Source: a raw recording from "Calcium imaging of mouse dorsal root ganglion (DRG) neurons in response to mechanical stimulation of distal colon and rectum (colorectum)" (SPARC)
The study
The authors image whole DRGs ex vivo, still connected to the colorectum, while the gut is stimulated mechanically (distension, mucosal shear) and then chemically, to characterise colorectal sensory neurons and map where they lie.

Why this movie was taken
It is one of many recordings, made across ganglia and stimuli, and was not chosen for what it shows. It films the S1 DRG of a female mouse (16.7 weeks, saline group). VGLUT2 sensory neurons express GCaMP6f (brighter when calcium rises); widefield. The stimulus, read from the file name, is fluid flow along the colorectal lining (mucosal shear); onset times are not recorded. Only a small share of a ganglion's neurons serve the colon. Top panel: fluorescence as deposited, reduced in size. Bottom panel: same field, aligned, showing each spot's rise over its baseline relative to its surroundings (black none, white 4%), lightly smoothed in space and time. It hides changes shared by the whole field; focus shifts, movement or drifting debris can light it up, and rings or crescents when tissue shifts are probably dust on the optics. 175 frames, one in 11 of 1922, so brief events can be missed. No time stamps (complete recordings of this series last about 30–35 s); scale not recorded.

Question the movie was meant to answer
Do any neurons in this ganglion change their calcium signal during mucosal shear, and if so which, when and where?

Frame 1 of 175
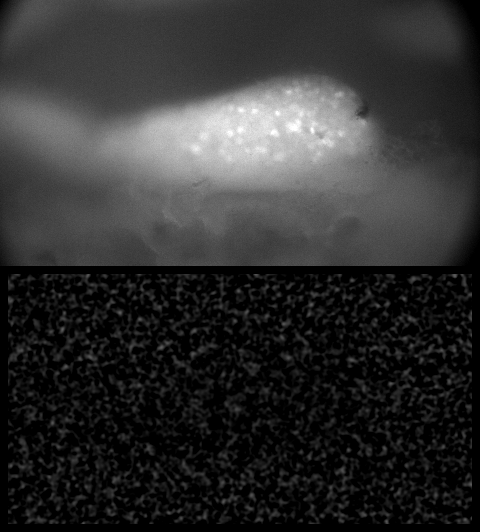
The S1 ganglion holds the cell bodies of sensory neurons that, in mouse, reach the colorectum mainly through the pelvic nerve. Each neuron is pseudounipolar: one branch of its axon runs to the periphery, the other to the spinal cord. In a shear-sensitive afferent, flow along the lining should deform the endings and open mechanically gated channels. The resulting spikes travel to the ganglion, and where they invade the soma, voltage-gated calcium channels open and GCaMP6f brightens. The soma thus reports firing that may have begun in the gut, and only the few colon-projecting cells should report the flow: tracing marked about 3% of VGLUT2 neurons in these lumbosacral ganglia as colorectal [PMC6513768].

At this moment the neurons look to be at rest. Several dozen round somata stand out in the thick part of the ganglion. The tapering end shows only diffuse glow, but it is not empty of cells: recordings of this ganglion at other focal depths show somata there, so its neurons are probably just out of focus. The brighter somata need not be active: more indicator, higher resting calcium or a position nearer the focal plane would each do this. The relative-change map carries only faint speckle, no denser over the ganglion than outside it, so no neuron shows a rise above its baseline. Whether flow has started cannot be told.

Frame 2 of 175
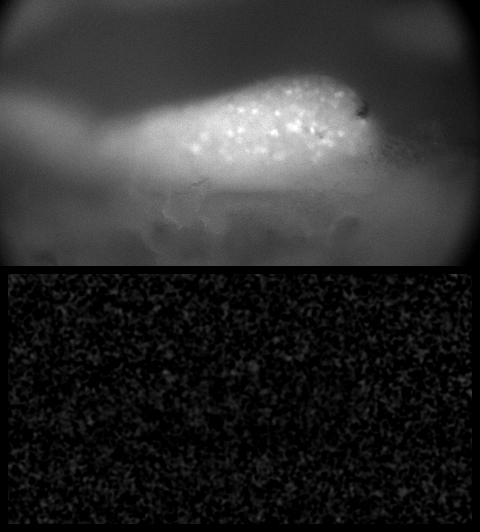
The neurons stay at rest over this interval. The same somata stand out at the same relative brightness, and the relative-change map still holds only faint speckle that reshuffles between the two frames. A slightly denser smudge near the ganglion's upper margin is no stronger than speckle elsewhere and has no clear soma-like outline, so I would not call it a response unless it persists and grows.

If the recording has the usual length of this series, about 0.2 s passed. GCaMP6f generally rises within tens to a couple of hundred milliseconds of a burst, so a strong volley invading an in-focus soma should have begun to show. Single spikes, or firing in deep, blurred cells, could still go unseen. The quiet fits either flow that has not started or colonic afferents that are not yet driven, and these frames cannot separate the two.

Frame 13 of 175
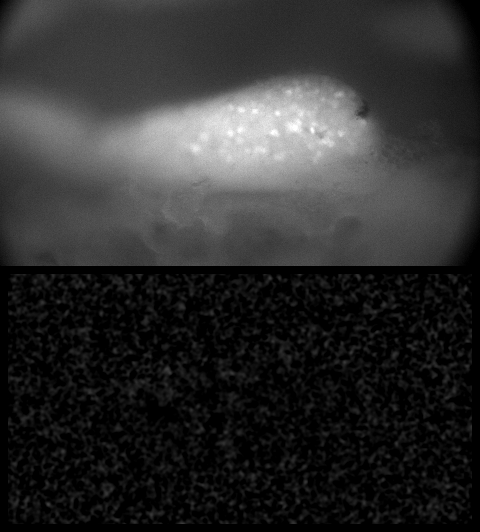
The ganglion's neurons remain quiet for roughly another 2 s, assuming the usual recording length. The same somata keep their relative brightness, and no soma-sized spot grows and holds in the relative-change map. The smudge near the upper margin in the last note did not persist, so it was noise rather than a slow calcium rise.

This stretch is more informative than the previous one. After a burst, GCaMP6f usually takes several hundred milliseconds or more to decay in a soma, so a strong response in an in-focus neuron should have spanned several of these frames. The neurons also show no detectable spontaneous transients, which fits other work in which most sensory neurons rest silently near a stable negative potential until their endings are driven. Probably either flow has not started, or it is not recruiting the visible cells. Sparse spikes and deep neurons could still be missed, as could a change shared by the whole ganglion.

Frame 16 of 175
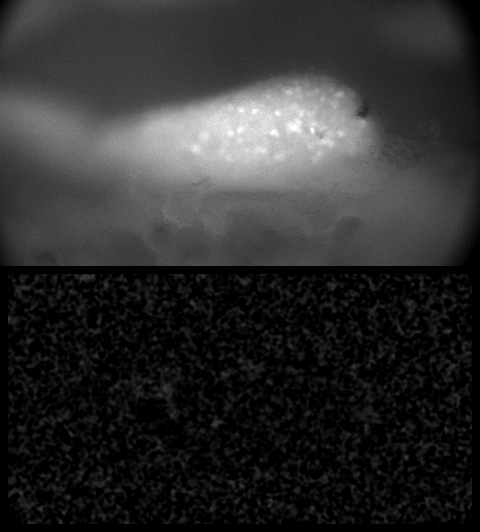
Two weak calcium signals may be starting over this half second or so (assuming the usual recording length), while the visible somata keep their relative brightness.

In the tapering part, just beyond the cluster of distinct somata, a diffuse patch stays in roughly the same place throughout, modestly above the speckle, with a darker area beside it. It has no soma outline here, but at another focal depth a compact, active soma lies within a few micrometres to a cell's width of this place, so a blurred neuron is the likelier source. The dark neighbour is weak evidence for movement, because the map shows change relative to surroundings and a broad glow can darken what lies next to it; the ganglion itself hardly moves in these frames.

A small speck at the taper-side edge of the visible somata appears faintly one frame earlier and is clearer in the current frame. A rise of one to a few percent in a soma-sized spot would fit one or a few spikes invading a neuron, but it is still too weak and short to be sure. Whether flow has begun cannot be told.

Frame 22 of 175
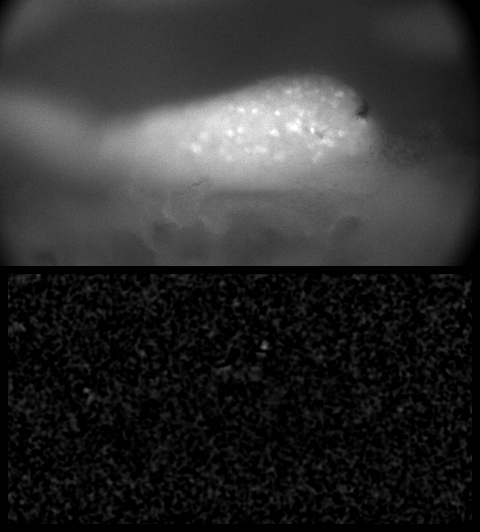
The weak signals of the last note die away, and no soma has convincingly started firing over the past second or so (assuming the usual recording length). The speck at the taper-side edge of the visible somata lasts one more frame, then fades within about half a second, as a small GCaMP6f signal would after one or a few spikes. The diffuse glow in the tapering part sinks over the same time, so it was not sustained activity.

The newest marks in the relative-change map are a compact spot at the upper margin of the thick part, short streaks and a faint patch just inside that margin, and a weaker spot by the notch beyond the tapering end. The streaks were only faintly present one frame earlier. Several of these marks lie along tissue edges, and the strongest sits beside a separate short bar and dark bands. A small tissue or focus shift, or a drifting particle, would produce that pattern, whereas a calcium rise should fill a rounded soma. Whether flow has begun remains unknown.

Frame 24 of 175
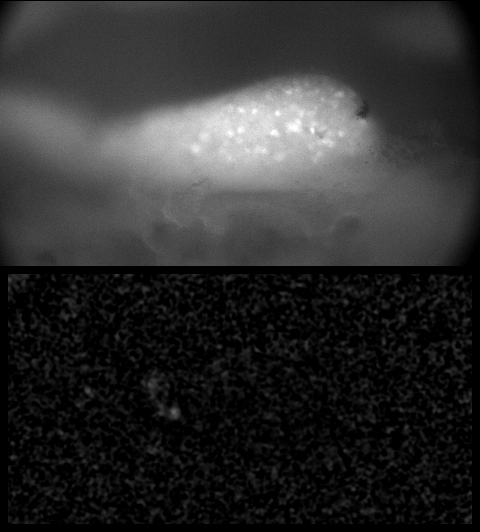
One neuron probably begins to respond, and at least one neighbour joins it. A compact, roughly soma-sized spot rises just beyond the last distinct somata, where the ganglion begins to taper, from nothing to a clear signal within about 0.4 s (assuming the usual recording length). A fainter, curved glow reaching toward the upper margin rises with it, beginning weakly one frame earlier.

The rounded spot fits a neuron below the focal plane, newly invaded by spikes. The curved glow is too broad for an axon, but recordings of this ganglion at other focal depths show two compact, active somata beneath it, one near the upper margin and one beside the first spot, so out-of-focus neurons are its likeliest source. The whole field steps by a small fraction of a cell at about this time, tissue outside the ganglion included, but a shift shared by everything would not light one rounded spot.

Several afferents starting together suggests a common drive such as flow reaching the gut. In another shear recording of this ganglion the same spot and the upper-margin cell begin to rise at almost the same point, which favours the stimulus over chance.

The patch and streaks near the upper margin of the thick part vanished within a frame, leaving only a thin sliver at the edge, which favours movement there over firing.

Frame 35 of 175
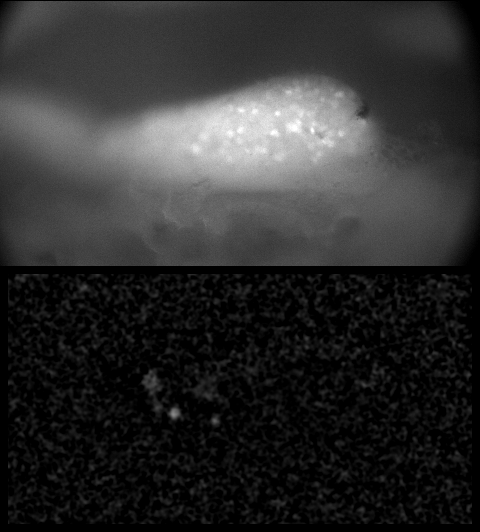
One neuron is now clearly responding: the spot just beyond the last distinct somata climbs to a peak of about 4% within the first second, keeps its place and rounded outline, and stays raised for the 2 s of this interval (assuming the usual length), falling by about a quarter from its peak by the end. The rise far outlasts the decay after a brief burst, so its axon is probably still delivering spikes that keep calcium entering. The dimming could be adaptation or slower firing. The upper-margin neuron in the taper stays raised with it as a blurred patch.

These two cells are probably colorectal mechanosensors. In recordings of this ganglion during graded distension, both spots rise and fall with successive pressure steps, and both begin at this same point in another shear recording. S1 afferents answering both distension and shear were absent from a large sample [PMC6513768], so flow may be stretching the gut wall here as well as shearing its lining; that is a guess.

A second cell, at the taper-side edge of the visible somata where the earlier speck lay, gives two separate brief rises, one weak about 0.7 s into the interval and a stronger one at its end. A broad patch farther toward the upper margin also appears; it could be a deeper neuron or slight movement.

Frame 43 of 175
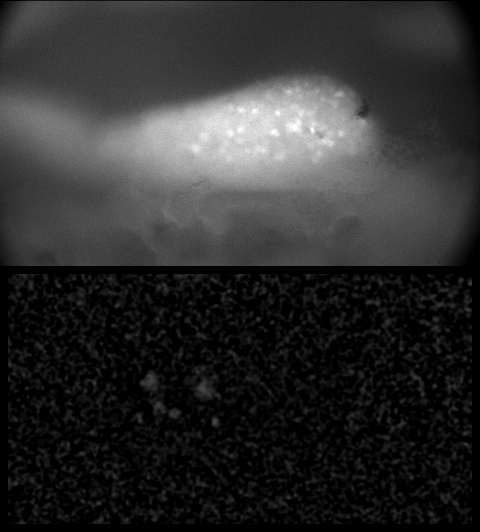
The first responding neuron, just beyond the last distinct somata, is winding down: its signal falls by more than half over roughly 1.5 s (assuming the usual length), unevenly. A single shut-off would probably give a faster, smoother GCaMP6f decay, so its axon may still be delivering spikes at a falling rate as its endings adapt or the stimulus weakens.

The second cell, at the taper-side edge of the visible somata, fades over the first frames, then brightens again in the same place for the last three, to about twice the strongest speckle. Brief, separate spike events in one soma fit: loss within about half a second is what a small GCaMP6f transient should do, and individual spikes have been resolved in this kind of preparation up to about 4 per second [PMC6513768].

The broad patch strengthens, the upper-margin neuron in the taper persists, and a small spot below it becomes more distinct. That small spot also has a compact soma beneath it at another focal depth, so it is probably a further blurred neuron. Uneven timing among these signals argues against one shared shift.

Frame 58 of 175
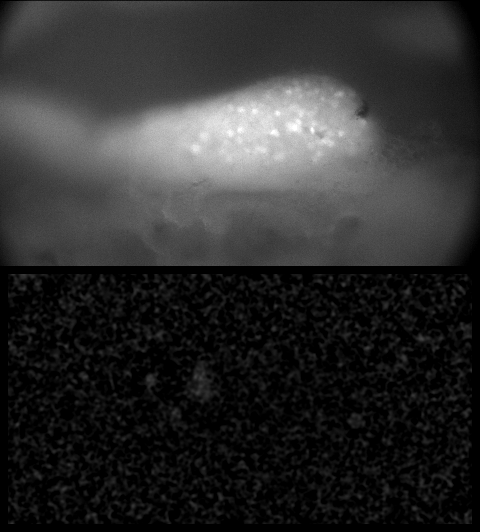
The first responding neuron, just beyond the last distinct somata, fires again rather than simply winding down. Its signal sinks close to the speckle, rebounds to a clear compact spot about half a second later (assuming the usual length), then falls, with one small further rise, to a faint smudge.

The second cell, at the taper-side edge of the visible somata, brightens twice: once as that rebound passes its peak, and again, more strongly, about 0.8 s later, before it is lost by the end. Its repeated return to one place makes a real soma very likely. The two cells rise and fall at different moments, so they receive separate spike trains. The first follows a long decline, as an adapting response would; the second keeps giving brief events with no such envelope, which could be ongoing firing unrelated to flow.

The broad patch toward the upper margin stays raised throughout, while the upper-margin neuron in the taper weakens and the small spot below it fades. Sustained firing in deep, blurred cells could explain the broad patch, but slow local movement remains possible. Most visible somata stay quiet.

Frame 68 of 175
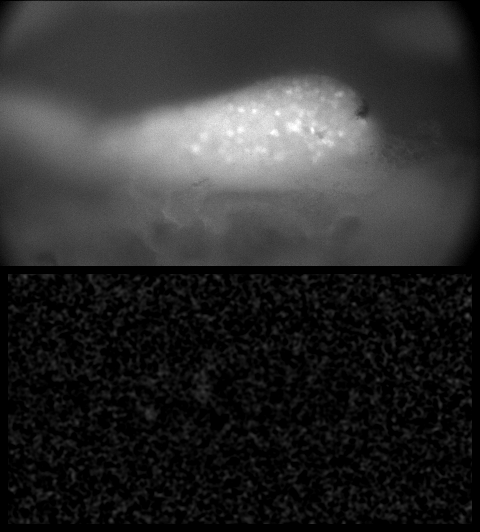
The first responding neuron, just beyond the last distinct somata, fires another short burst. Its smudge sinks into the speckle, returns as a compact spot in the same place for a few tenths of a second, then is gone at the end (assuming the usual length). Each rebound is smaller than the one before, as expected if its endings are adapting or the drive is fading, though irregular firing is not excluded. The second cell, at the taper-side edge of the visible somata, gives no event in this interval.

As the first neuron fades, a small spot appears farther into the tapering end, about a cell's width from the one that brightened and faded earlier. With a single clear frame it is provisional, but a compact, active soma lies at just this place at another focal depth, so a separate blurred neuron is more likely than a drifting particle.

The broad patch dims by only about a quarter over this stretch of nearly 2 s, while the upper-margin neuron in the taper falls close to the speckle. Slow calcium clearance as firing falls would fit both. Most visible somata stay quiet.

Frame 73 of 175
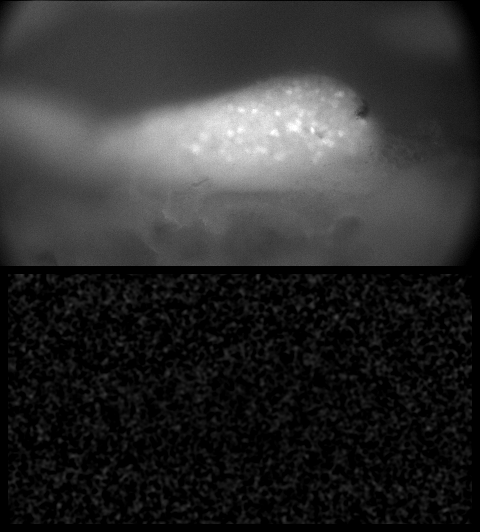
The cells that rose together return to rest over about 1 s, assuming the usual recording length, but the second cell fires once more. At the taper-side edge of the visible somata a small spot appears for about two frames and fades. It is weak, but it lies where that cell brightened before and has the same brief course, so one or a few spikes are the likeliest cause.

The small spot in the tapering end stays in place and dims over roughly half a second, which fits a blurred neuron clearing calcium after a short burst. The broad patch also fades into the speckle, losing about half its remaining signal. A darker area lies beside it as it fades, so tissue settling back is possible, though the map darkens the surroundings of any broad glow. The first responding neuron shows no new burst.

The shared decline of the first neuron, the upper-margin neuron and the broad patch could mean that flow has stopped or weakened or that endings have adapted. The second cell's single event shows that it follows a different drive.

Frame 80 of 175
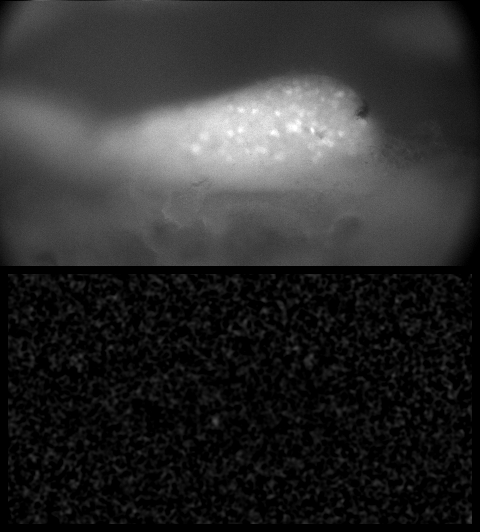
The ganglion stays quiet for about another second (assuming the usual recording length), then the second cell fires again. A compact spot appears one frame before the end and strengthens slightly in the current frame, at the taper-side edge of the visible somata and, within measurement error, exactly where that cell brightened before. A rise within about 0.2 s in a small, rounded spot fits calcium entering a soma as one or a few spikes arrive.

This event comes about 1.7 s after the previous one. The first responding neuron and the tapering-end spot show no new burst, and the broad patch does not return. A cell that keeps firing while the neurons that rose together have fallen silent is probably not answering the same stimulus: irregular ongoing firing fits, though an ending still under uneven load is not excluded.

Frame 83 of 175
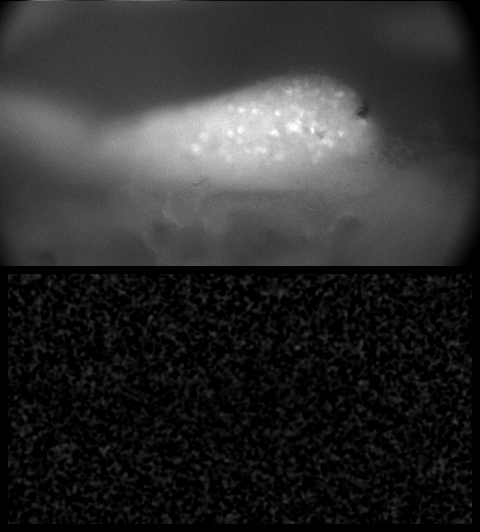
The second cell, at the taper-side edge of the visible somata, clears its calcium again. Its spot drops to a faint trace in the next frame and is lost in the speckle after that, within about 0.4 s if the recording has the usual length. One or a few spikes invading the soma would produce this: a little calcium enters and is soon buffered and pumped out, and the small GCaMP6f signal falls below what can be detected. The quick rise and slower fall repeat the course of its earlier events, so a chance fluctuation is unlikely.

No other soma brightens, and the first responding neuron and the tapering-end spot stay at rest. For the neurons that rose together earlier, the lull continues. It still fits weakened or stopped flow or adapted endings.

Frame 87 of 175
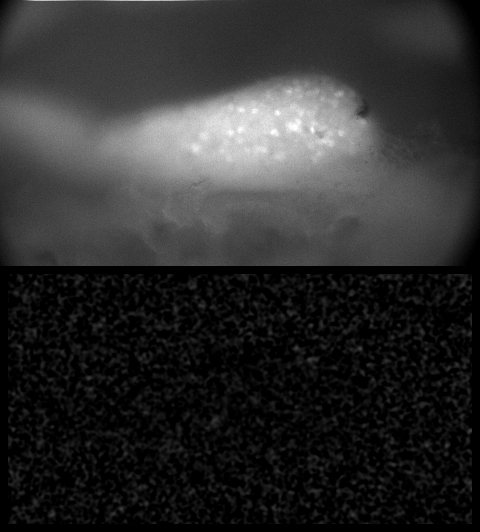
The neurons that rose together stay at rest for roughly another 0.7 s, assuming the usual recording length, while the second cell probably begins another event. In the newest frame a faint smudge appears at the taper-side edge of the visible somata, at that cell's place. It is barely stronger than the speckle, but the position, and an interval of about 1.5 s since the last event, match the cell's earlier firing.

Neither the first responding neuron nor the tapering-end cell fires clearly. The lull has now outlasted the gaps that separated the first neuron's earlier bursts. That makes an ordinary pause between bursts less likely and favours a weaker or absent drive, or adapted endings, though one irregularly firing cell is a thin basis for this. The broad patch near the upper margin has not returned either, so whatever produced it, deep activity or tissue movement, has also subsided.

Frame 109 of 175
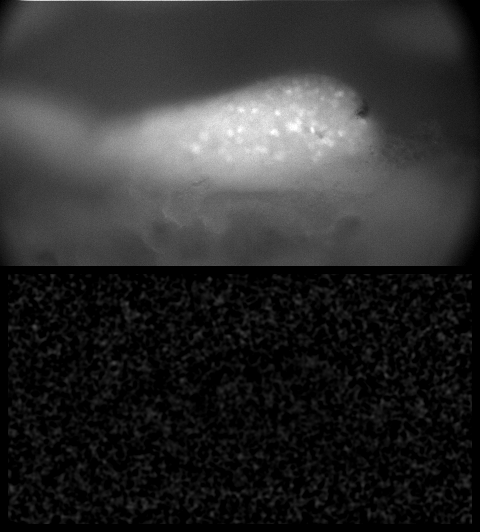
The second cell, at the taper-side edge of the visible somata, fires three separate times while the rest of the ganglion stays quiet. Over about 4 s (assuming the usual recording length), its spot peaks at the start of the interval, again about 2 s later, and a third time, more strongly, about 1 s after that, and is gone by the end. Each event jumps up within one or two sampled frames and fades over about half a second or more, the course expected of GCaMP6f after one or a few spikes, with calcium cleared in between.

The spot returns to one place and has no dark partner, so chance or a tissue shift is a poor explanation. The first responding neuron and the tapering-end cell stay near or within the speckle, so no drive is reaching these cells together. The irregular gaps fit ongoing firing in one cell. The same cell also fires irregularly before the first pressure step in a distension recording of this ganglion, so it does not need flow to be active.

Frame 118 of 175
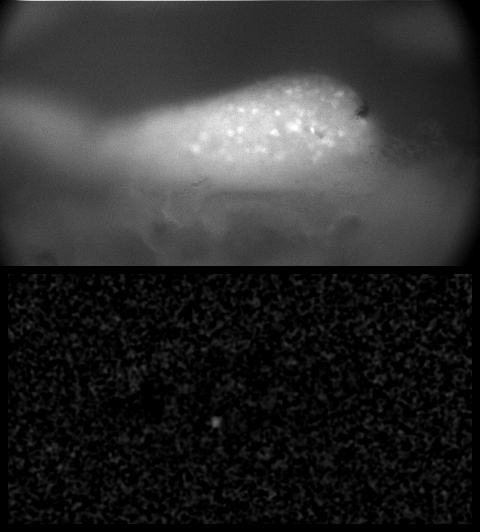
The neuron at the taper-side edge of the visible somata fires twice more. From rest, its compact spot rises within about 0.4 s, holds briefly and fades almost to the speckle within another 0.5 s, then returns in the same place and is strong again in the current frame. The two events begin about 1.3 s apart, assuming the usual recording length, a little closer than most of its earlier ones. Each probably reports one or a few spikes that open calcium channels in the soma, with pumps and buffers clearing most of the calcium before the next: in this kind of preparation a single spike raised GCaMP6f by about 3% [PMC6513768], close to what is seen here. An intrinsic firing rhythm or input from some other ending would fit; pulses of flow or muscle contraction are possible, but without a stimulus trace nothing ties the events to them.

A faint patch with a darker neighbour reappears in the tapering part towards the end. That pairing may be slight tissue movement, but the earlier events came without a comparable pair, so movement alone is a poor explanation for the spot. The first responding neuron gives no clear burst.

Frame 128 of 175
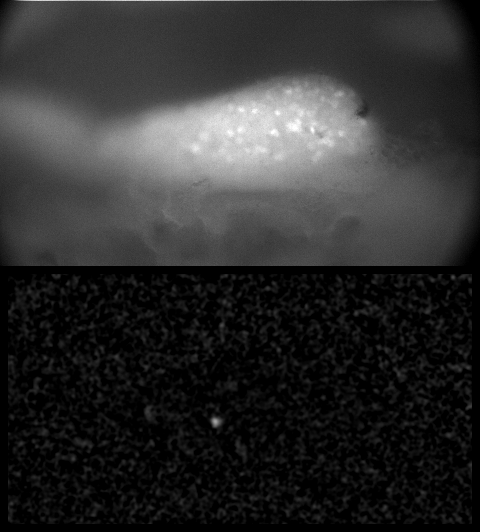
The neuron at the taper-side edge of the visible somata fires faster, so its calcium no longer clears between events. Its spot dims for about half a second without vanishing, jumps up, declines a little, then jumps again to end at its strongest so far. These two new events begin about 0.9 and 0.7 s after the ones before them (assuming the usual recording length). Each influx therefore adds to what the last left behind; such summation begins above about one spike every 2 s in these somata [PMC6513768]. It is the same irregular firing at shorter intervals rather than a separate kind of sustained response. The rise stays below 4%, though blur from surrounding tissue may dilute the soma's true change.

The patch and dark neighbour in the tapering part fade while this neuron brightens, which further separates its activity from any movement. Farther into the taper a faint crescent appears in the last two frames. The ganglion does not shift at that moment, and a compact soma lies at this place at another focal depth, so a blurred neuron beginning to fire is more likely than dust. The first responding neuron gives no clear burst.

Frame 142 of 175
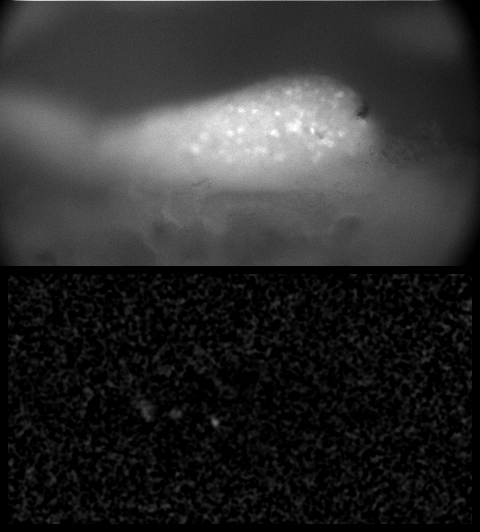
The neuron at the taper-side edge of the visible somata pauses, then fires twice. Its spot dims and is lost in the speckle within about 0.9 s (assuming the usual recording length), returns abruptly to a moderate level, and about 0.7 s later jumps to a peak as strong as any so far before falling again by the current frame. The spikes probably stopped long enough for pumps and buffers to clear the calcium, and two closely spaced events then summed. Gaps of about 1.5 s and 0.7 s in succession argue against a strict rhythm.

The first responding neuron, just beyond the last distinct somata, probably fires weakly again: a rounded rise of about 1.5% emerges at exactly its place over the last few frames. It begins before the whole field takes a small step in the newest frame, so movement is not the cause of its onset. Farther into the taper, the blurred neuron's patch stays faintly raised, dips for about a frame, then strengthens again. Most visible somata stay quiet.

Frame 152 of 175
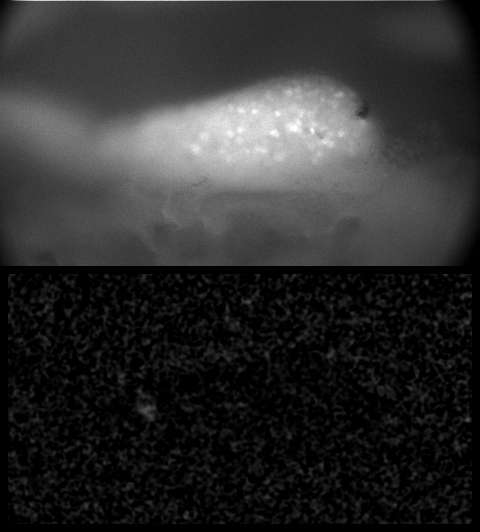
The neuron at the taper-side edge of the visible somata fires again and then goes quiet. Its spot first dims, jumps to a bright, compact peak within about 0.4 s, then weakens to a smudge and is lost by the end, roughly 1 s after the peak (assuming the usual recording length). Calcium was probably still clearing from the last event when new spikes arrived, after which firing paused long enough for pumps and buffers to restore baseline.

The weak rise in the first responding neuron, just beyond the last distinct somata, vanishes early, so that cell did not resume sustained firing.

The patch farther into the taper strengthens to its brightest so far, becomes rounder midway and persists after the other cell falls silent. A deep, blurred neuron firing steadily is the likeliest source: its position matches a compact soma seen at another focal depth, which in a second shear recording also stays raised for many seconds. The small step of the whole field just before this interval could add to the patch's ragged outline, but the patch was already rising before that step. Most visible somata stay quiet.

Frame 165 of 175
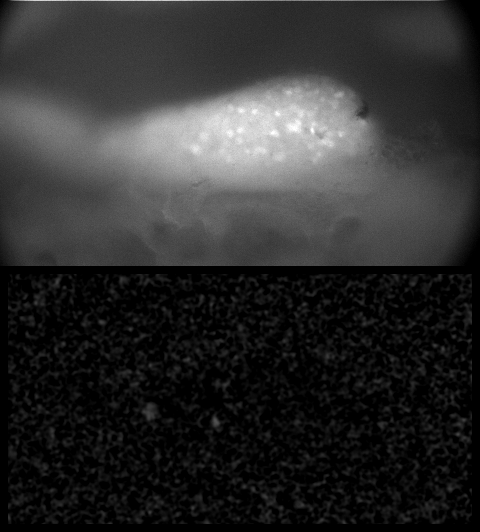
The neuron at the taper-side edge of the visible somata fires twice more, so its silence was only another pause. Its compact spot returns within about 0.4 s (assuming the usual recording length), holds briefly, fades and is lost for most of a second, then reappears in the same place in the last two frames. Pumps and buffers probably clear the calcium in each gap. The events are now nearly 2 s apart, so the irregular firing continues at a slower pace.

The blurred neuron farther into the taper stays raised throughout and becomes more compact, dimming a little and spreading at the end. Its steady position and rounder outline fit a soma kept loaded with calcium by sustained firing. Because it stays raised while the other cell cycles on and off, the two do not share one drive. The sustained cell could be a slowly adapting afferent under load, but its late start gives no stimulus to tie it to; the cycling cell looks like ongoing firing. Most visible somata stay quiet.

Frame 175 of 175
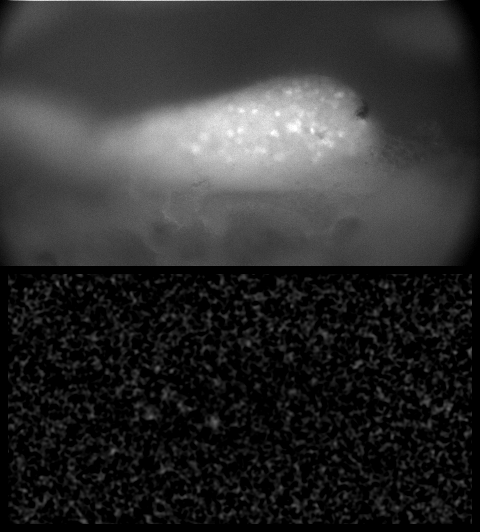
The neuron at the taper-side edge of the visible somata ends one event and starts another as the recording closes. Its spot fades over about half a second (assuming the usual recording length), stays lost in the speckle for roughly a second, then reappears in place in the last two frames. The speckle is stronger in the final frame, probably because smoothing has fewer frames to draw on, but the spot is already clear one frame earlier, and its roughly 2 s spacing fits the recent events.

The blurred neuron farther into the taper stays raised but weaker and more ragged, with fainter glow coming and going beside it. Slower firing, or neighbouring blurred cells joining, would fit; slight movement is not excluded.

Overall, the neuron at the taper-side edge has fired brief events from early in the recording to its end, while the neuron just beyond the last distinct somata gave one long response early on and a blurred neuron in the taper one long response late. The early response is the best candidate for a reaction to flow, because the same cell begins at the same point in another shear recording and follows the pressure steps during distension. Most visible somata stay quiet.

